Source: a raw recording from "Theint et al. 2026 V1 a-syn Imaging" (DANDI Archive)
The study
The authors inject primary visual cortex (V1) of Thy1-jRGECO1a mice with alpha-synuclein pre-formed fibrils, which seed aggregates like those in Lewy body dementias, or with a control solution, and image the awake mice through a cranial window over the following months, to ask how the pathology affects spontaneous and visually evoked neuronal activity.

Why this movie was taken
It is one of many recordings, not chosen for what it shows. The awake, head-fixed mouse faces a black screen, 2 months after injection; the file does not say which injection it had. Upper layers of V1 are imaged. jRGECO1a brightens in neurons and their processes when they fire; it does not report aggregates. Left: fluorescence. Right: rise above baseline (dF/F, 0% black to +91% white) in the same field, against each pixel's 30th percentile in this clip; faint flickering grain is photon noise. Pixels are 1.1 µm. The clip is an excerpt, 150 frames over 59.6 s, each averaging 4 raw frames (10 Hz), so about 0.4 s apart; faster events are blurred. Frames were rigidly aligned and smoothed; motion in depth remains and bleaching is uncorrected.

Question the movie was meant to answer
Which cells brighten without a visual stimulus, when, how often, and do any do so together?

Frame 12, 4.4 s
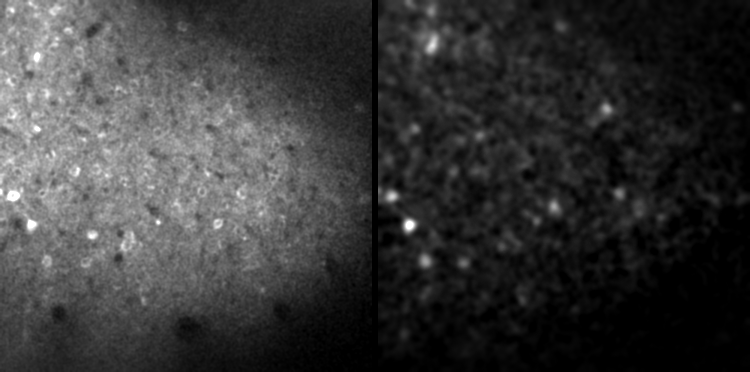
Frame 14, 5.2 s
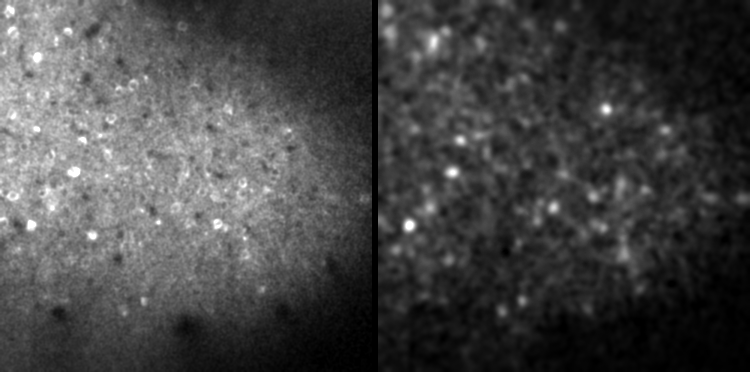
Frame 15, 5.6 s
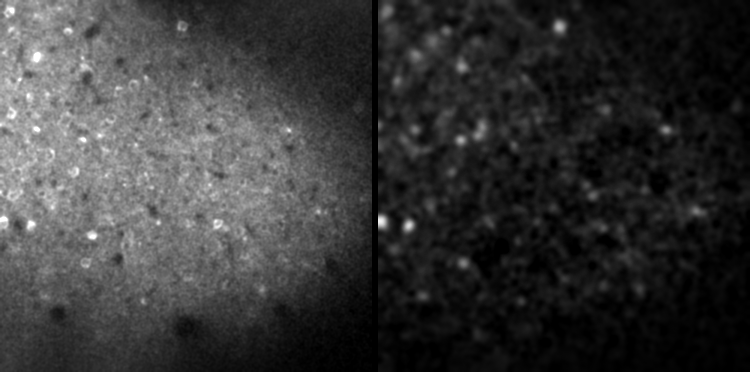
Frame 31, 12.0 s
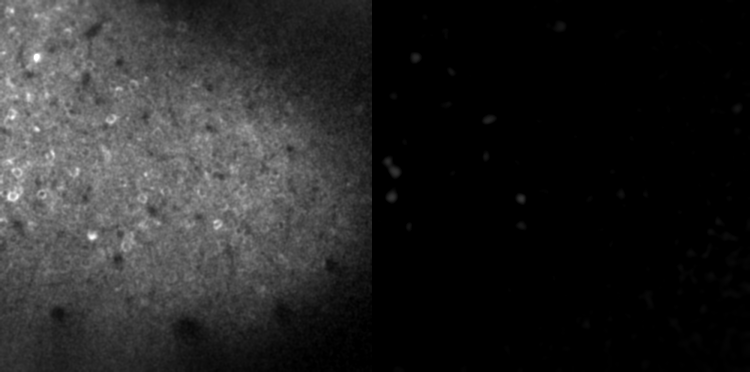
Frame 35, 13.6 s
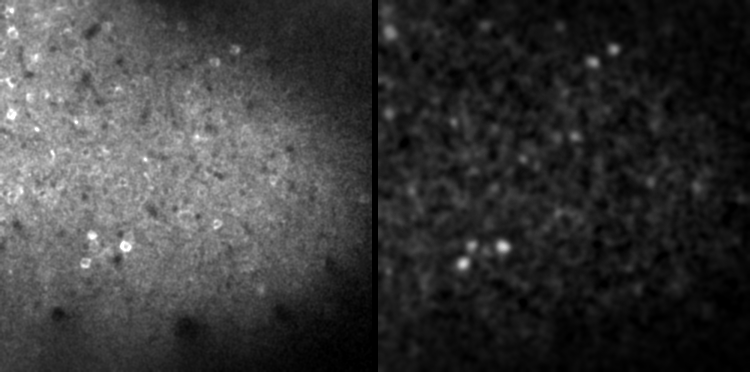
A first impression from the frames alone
The same widely separated neurons appear to be recruited together in waves tens of seconds apart. Three somata arranged in a short oblique row near one edge are up together at 4.4-4.8 s and again at 40.8 s. Two of them return together at 50.8-52.4 s. The soma at the opposite edge joins them at 4.8, 40.8 and 52.4 s. The notes conclude that each wave engages changing subsets, but this group looks partly repeated. A recurring ensemble without a stimulus would fit shared recurrent or state-linked input. The 40.8 s case is the strongest because tissue texture was close to normal; 4.8 and 52.4 s overlap tissue movement.

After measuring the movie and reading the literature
Four distant visual neurons twice light up together
In one minute of recording from a mouse facing a black screen, four visual-cortex neurons, one about 0.35-0.39 mm from the other three, lit up together twice, 36 s apart, but about a third of comparable foursomes that were active in the first event also repeat, so this foursome is not special.

Visual-cortex neurons fire without a stimulus, often in waves that recruit many cells. Do four cells, three near one edge of the field and one 0.35-0.39 mm away, belong together beyond riding those waves? The tests that matter came out mixed. In frames after the event that defined the group, in bins that do not split the second event, the quartet's joint firing is not significant (p=0.11; three or more cells p=0.15). Of comparable quartets active in that first event, 34% also have a later four-cell bin. The whole-session test and any test against behaviour could not be run.

The events themselves are real. All 4 of 4 cells brighten at 4.4-4.8 s and at 40.8-41.6 s. Three of 4 (A, C, D) do so at 51-53 s with B silent, and 3 of 4 (A, B, D) at 19.2-20.0 s, which the first reader missed. The somata brighten in place, with about 0.2 px residual shift. Tissue structure is disturbed near 5 s and most near 52 s, mildly at 40.8 s and little at 19.6 s. Yet C and D fire mostly in below-median focus (12 of 14 and 18 of 21 frames), so movement and brain state remain entangled.

Over the whole clip, keeping each cell's number of active bins and each bin's number of active cells, 2 four-cell bins occur against 0.20 expected (p=0.012; p 0.010-0.054 across thresholds). That is uncorrected for choosing the four afterwards. Pair correlations stay positive, 0.23-0.38, after removing population, focus and field signals, but most greedily assembled quartets are more correlated. Across 196 sites, 25,416 quartets repeat against 14,203 expected: mild excess repetition is a property of the field. Overlap is raised between 4.8 and 40.8 s (14 sites against 9.0) but not between 4.8 and 52 s (13 against 12.8).

In 5 of 5 movies distant pairs keep some correlation between halves (r 0.15-0.25; cell-free points 0.01-0.04). The repeated-quartet excess holds in only 3 of 5, and 2 of 5 without poor frames. It occurs in another mouse and under gratings, and no injection label is known, so nothing points to pathology.

Processing did not create the events, but averaging to 0.4 s can make near events look simultaneous, and one minute leaves two four-cell events. The best account is ordinary spontaneous co-activity with weak preferential coupling; arousal or wiring as its cause is inference. Recurring spontaneous ensembles in awake mouse visual cortex are published (PMC8376248, opened), so nothing is left as new beyond another example. The source preprint could not be opened.

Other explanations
1. Common wave plus high individual rates, chosen with hindsight, no preferential coupling (about 18%). For: points (a)-(c) above; the 12/129 windows share 13 sites against 12.8 expected. Against: positive pair correlations after regression; field-wide excess; 12/102 share 14 against 9.0, p=0.019.
2. Movement in depth as the sole cause (about 4%). For: focus quality falls with population activity (r -0.53); D and C track it (r -0.43, -0.34; 18 of 21 D frames and 12 of 14 C frames lie below median focus); the 4.8 and 52 s events overlap disturbed frames; in clean frames three-or-more bins are often no longer significant (p 0.028-0.12 at threshold 5). Against: 19.6 s and 40.8 s are near-normal; A and B do not track focus clearly (r -0.16, 0.17); cell-free points show little split-half structure.
3. Neuropil or scan ghost (<2%). Against: background subtracted, soma-shaped rises, B and D dissociate.
4. A fixed ensemble, or one due to synuclein pathology (about 3%). Against: B missing once and C missing once in four joint events; injection unknown; similar weak structure in other mice and under gratings.

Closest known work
Nearest: PMC8376248 (Perez-Ortega et al., eLife 2021; passages opened). Same: awake head-fixed mouse visual cortex L2/3, spontaneous activity before a static screen, ensembles found above circular-shift surrogates, some related to locomotion. Differs: GCaMP6, blue screen, 5 min sessions over weeks, no injection. 
PMC8643497 (Brain Commun 2021; passages opened). Same: awake two-photon imaging after fibril seeding with pairwise correlations. It reports higher correlation during whisking, no difference when stationary. Differs: somatosensory cortex, striatal injection, 9 months.
Left as new: nothing beyond one more example, in jRGECO1a data.

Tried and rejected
- First null on activity bins was inflated by long events in adjacent bins; replaced by onsets and non-adjacent bins.
- Bin offsets 1 and 2 split the 40.8 s event into two bins ("3" four-cell bins, p 0.002-0.005); there are only 2 distinct events, so offset 0 is now the main figure.
- Circular shifts ignore the common wave; not relied on.
- Scan ghost, whole-group recurrence at 52 s, and "only in displaced frames": all rejected.
- Could not be run: whole-session 10 Hz test, behaviour regressors, cell matching across movies.
- Controls: extraction recovers the visible events at frames 12-13, 103 and 130-132; cell-free points as negative control.
- Processing: alignment, 4-frame averaging and smoothing cannot make four separated somata rise at once. Averaging over 0.4 s can make events up to 0.4 s apart look simultaneous, and a 60 s excerpt leaves only two four-cell events.

